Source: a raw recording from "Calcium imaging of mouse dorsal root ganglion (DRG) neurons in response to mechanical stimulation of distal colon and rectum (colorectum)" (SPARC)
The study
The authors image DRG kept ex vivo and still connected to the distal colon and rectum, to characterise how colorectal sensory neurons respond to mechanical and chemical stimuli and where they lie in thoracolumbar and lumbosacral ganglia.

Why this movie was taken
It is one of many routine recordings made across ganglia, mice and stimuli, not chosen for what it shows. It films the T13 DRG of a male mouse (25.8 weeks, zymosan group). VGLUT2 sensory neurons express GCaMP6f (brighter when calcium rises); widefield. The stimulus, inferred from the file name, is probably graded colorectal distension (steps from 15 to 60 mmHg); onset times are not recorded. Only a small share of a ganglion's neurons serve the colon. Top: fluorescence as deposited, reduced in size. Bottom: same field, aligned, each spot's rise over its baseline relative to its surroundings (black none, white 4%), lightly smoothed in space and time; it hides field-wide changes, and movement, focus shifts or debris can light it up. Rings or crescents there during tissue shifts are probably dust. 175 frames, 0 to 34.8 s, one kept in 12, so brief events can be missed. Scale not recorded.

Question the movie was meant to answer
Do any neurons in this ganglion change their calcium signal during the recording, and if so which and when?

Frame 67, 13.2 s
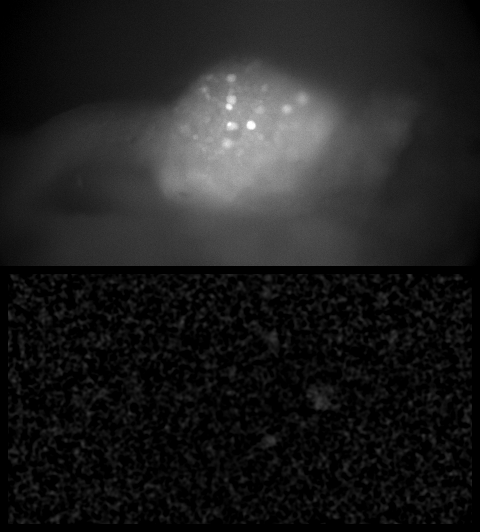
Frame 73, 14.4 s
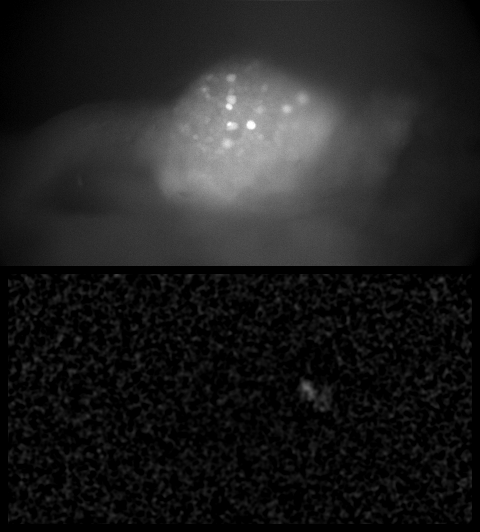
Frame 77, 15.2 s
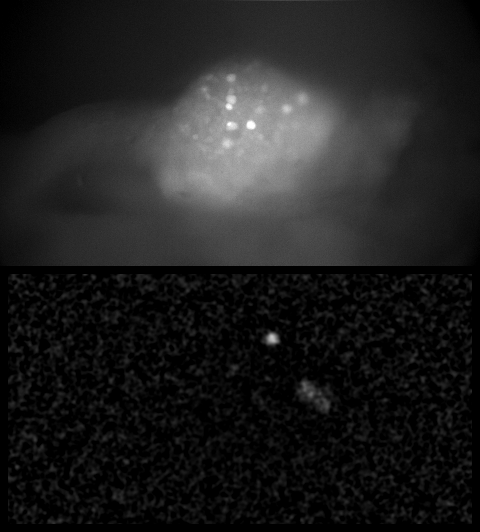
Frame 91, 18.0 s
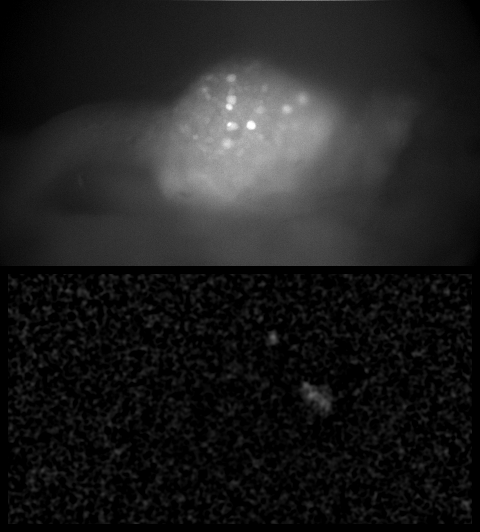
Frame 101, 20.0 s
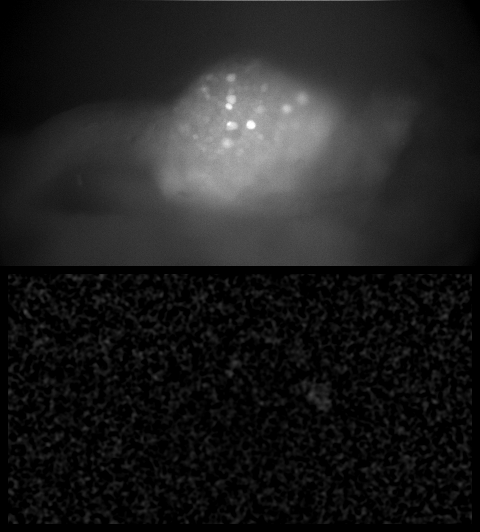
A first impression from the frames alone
Small calcium event, about 1 s of quiet, then a flat-topped bout in one dim neuron. Seen: a weak soma-sized signal at about 13.0-13.8 s, nothing above the flicker at 14.8 s, then a compact rise from 15.0 s at the same spot. It holds near 5% over its surroundings from about 15.6 to 16.8 s, falls to about a third by 18.0 s and leaves a weak tail to about 21 s. Established: GCaMP6f in DRG somata usually recovers 1-2 s after a spike (PMC6513768), so a flat top over a second long needs continued calcium entry. Inference: the flat top and sharp end look like a spike train that starts and stops abruptly, that is burst firing, and less like one volley decaying. This is the clearest neuronal event in the movie.

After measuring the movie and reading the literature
One sensory-ganglion neuron fires in separate short bouts
One nerve cell in a mouse sensory ganglion gave a small calcium blip and, about a second later, a two-second response that looks like several impulses in a row; in a second recording what is very probably the same cell was active before the inferred gut stretch began, so its firing may be its own, but this is not settled.

What cannot be tested comes first. There are no stimulus times, full-rate frames, electrode or nerve block, so spike number, cause and mechanism stay open. Everything below concerns one cell.

The observation is real. At the ganglion's upper margin a soma-sized spot brightens weakly at 13.0-13.8 s, is quiet at 14.0-14.8 s, then jumps at 15.0-15.2 s. It stays about 5-7% above its surroundings to 17.0 s, then falls with a time constant of 0.7-0.9 s. These values come from the deposited panel without temporal smoothing, so the processed panel did not create them. The first event is about a fifth of the second, 8 SD above earlier windows, and has its footprint. The signal does not travel and has no dark partner. The slow tissue drift that overlaps it also occurs in two shear movies where this spot is silent.

The first reader's biology is partly supported. Transients in these neurons usually recover in 1-2 s, so a level held about 1.8 s suggests repeated spikes. The top ripples more than any of 116 control windows, as a train could, but keeping one frame in 12 can alias ripple. 'Burst firing' therefore means only a short train, and a saturated indicator is not excluded.

The first reader could not see that the cell is out of focus here. In the second layer (Lyr2_2) a sharp soma lies within 0.2 px of the same centre and brightens by about 28%. It is very probably the same cell, though two cells stacked in depth remain possible. There it is active from the first frame, before the first inferred step at about 5.8 s, and gives no new response in any of four steps. In the main movie it is silent in three of four inferred steps.

Some evidence goes the other way. The cell is active in both distension movies and in neither shear movie. Its small first event falls within 0.2 s of inferred step 2, a 4.7% coincidence, and the bout lies within that step, a 35% coincidence. In Lyr2_2 the decay is much slower (2.4-2.8 s) and begins just after step 1. I therefore put ongoing discharge at only about 55%, and a history-dependent distension response at about 37%. Step times are themselves inferred from tissue jumps.

Nothing shows that the cell serves the colon or that zymosan matters. The source text I read describes evoked responses only. The nearest paper opened already reports spontaneous calcium transients in DRG neurons of inflamed mice (PMC11017743). What remains is one clean but ordinary example. The cheap decisive test is the full-rate files of both layers aligned to valve commands.

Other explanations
1. Response to distension step 2 (about 13.2-18 s), about 37%, including adapting or history-dependent responses. For: prelude timing (chance 4.7%), bout inside the step, 2 of 2 distension and 0 of 2 shear movies active. Against: no response in the larger-displacement steps 3 and 4 (means 0.07 and -0.03%), nor step 1; Lyr2_2 activity precedes step 1 and no step there evokes a new rise.

2. One volley with slow indicator decay, no train, about 10%. For: the final fall has an ordinary GCaMP6f time scale. Against: the level holds about 1.8 s, with ripple, before falling.

3. Plateau set by indicator saturation, about 15%; it can coexist with a train. Against: ripple here, and dips and rises at a high level in Lyr2_2. Not excluded, because defocus prevents direct amplitude comparison: peak percent differs about fourfold but the fitted integrated increment only about twofold.

4. Two different cells stacked in depth, about 5%. If so, the pre-stimulus evidence from Lyr2_2 does not apply to this cell.

5. Motion, focus or debris, about 2%. Against: fixed centre, no dark partner, same drift in silent movies.

6. Illumination-onset activity, about 5%, for the Lyr2_2 start only; it cannot explain 13-17 s here.

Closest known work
Nearest: PMC11017743 (passages opened). Same: spontaneous calcium transients in DRG neurons of mice with inflammation, mostly blocked by nerve lidocaine; it warns that spikes in short bursts are hard to count. Differs: GCaMP6s, in vivo, L4, paw and joint inflammation. Left as new: only one possible example in an ex vivo T13 ganglion with colon attached; no new principle.

PMC7991386 (opened). Same lab, indicator and stimuli. Differs: evoked transients only in what I read.

PMC6513768 (passages opened). Transients over 3% usually recover in 1-2 s, with summation above 0.5 Hz; this supports the first reader's 'established' statement. Differs: L5-S1, evoked.

PMC12140901 (passages opened). Sporadic firing of clustered neighbours after nerve injury. Differs: injury, clusters; here one soma.

PMC3791392 (passages opened). Ongoing calcium discharge in colonic afferent endings under maintained stretch. Differs: endings, stretched gut.

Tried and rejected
- Prelude as a tissue-shift artefact: rejected by template fit with gradient and brightness regressors and by spatial correlation 0.59.
- Lyr1 and Lyr2 as simultaneous planes: not supported. Step jumps differ by about 0.8-1 s and the cell's traces do not match at any lag tested.
- Bouts consistently locked to steps: not found.
- Using other spots to show widespread pre-step activity: 6 of 13 (main) and 5 of 14 (Lyr2_2) spots passed a half-maximum test before step 1. I do not use these counts, because many are slow, weak or follow tissue displacement, and percentages vary with baseline choice.
- A small bump at 19.2 s in the tail: centre +0.52 grey levels, ring 0.00; single instance, not claimed.
- Spike counting from the ripple: abandoned, since 1 frame in 12 is kept.
- A script failure was rerun as a check.

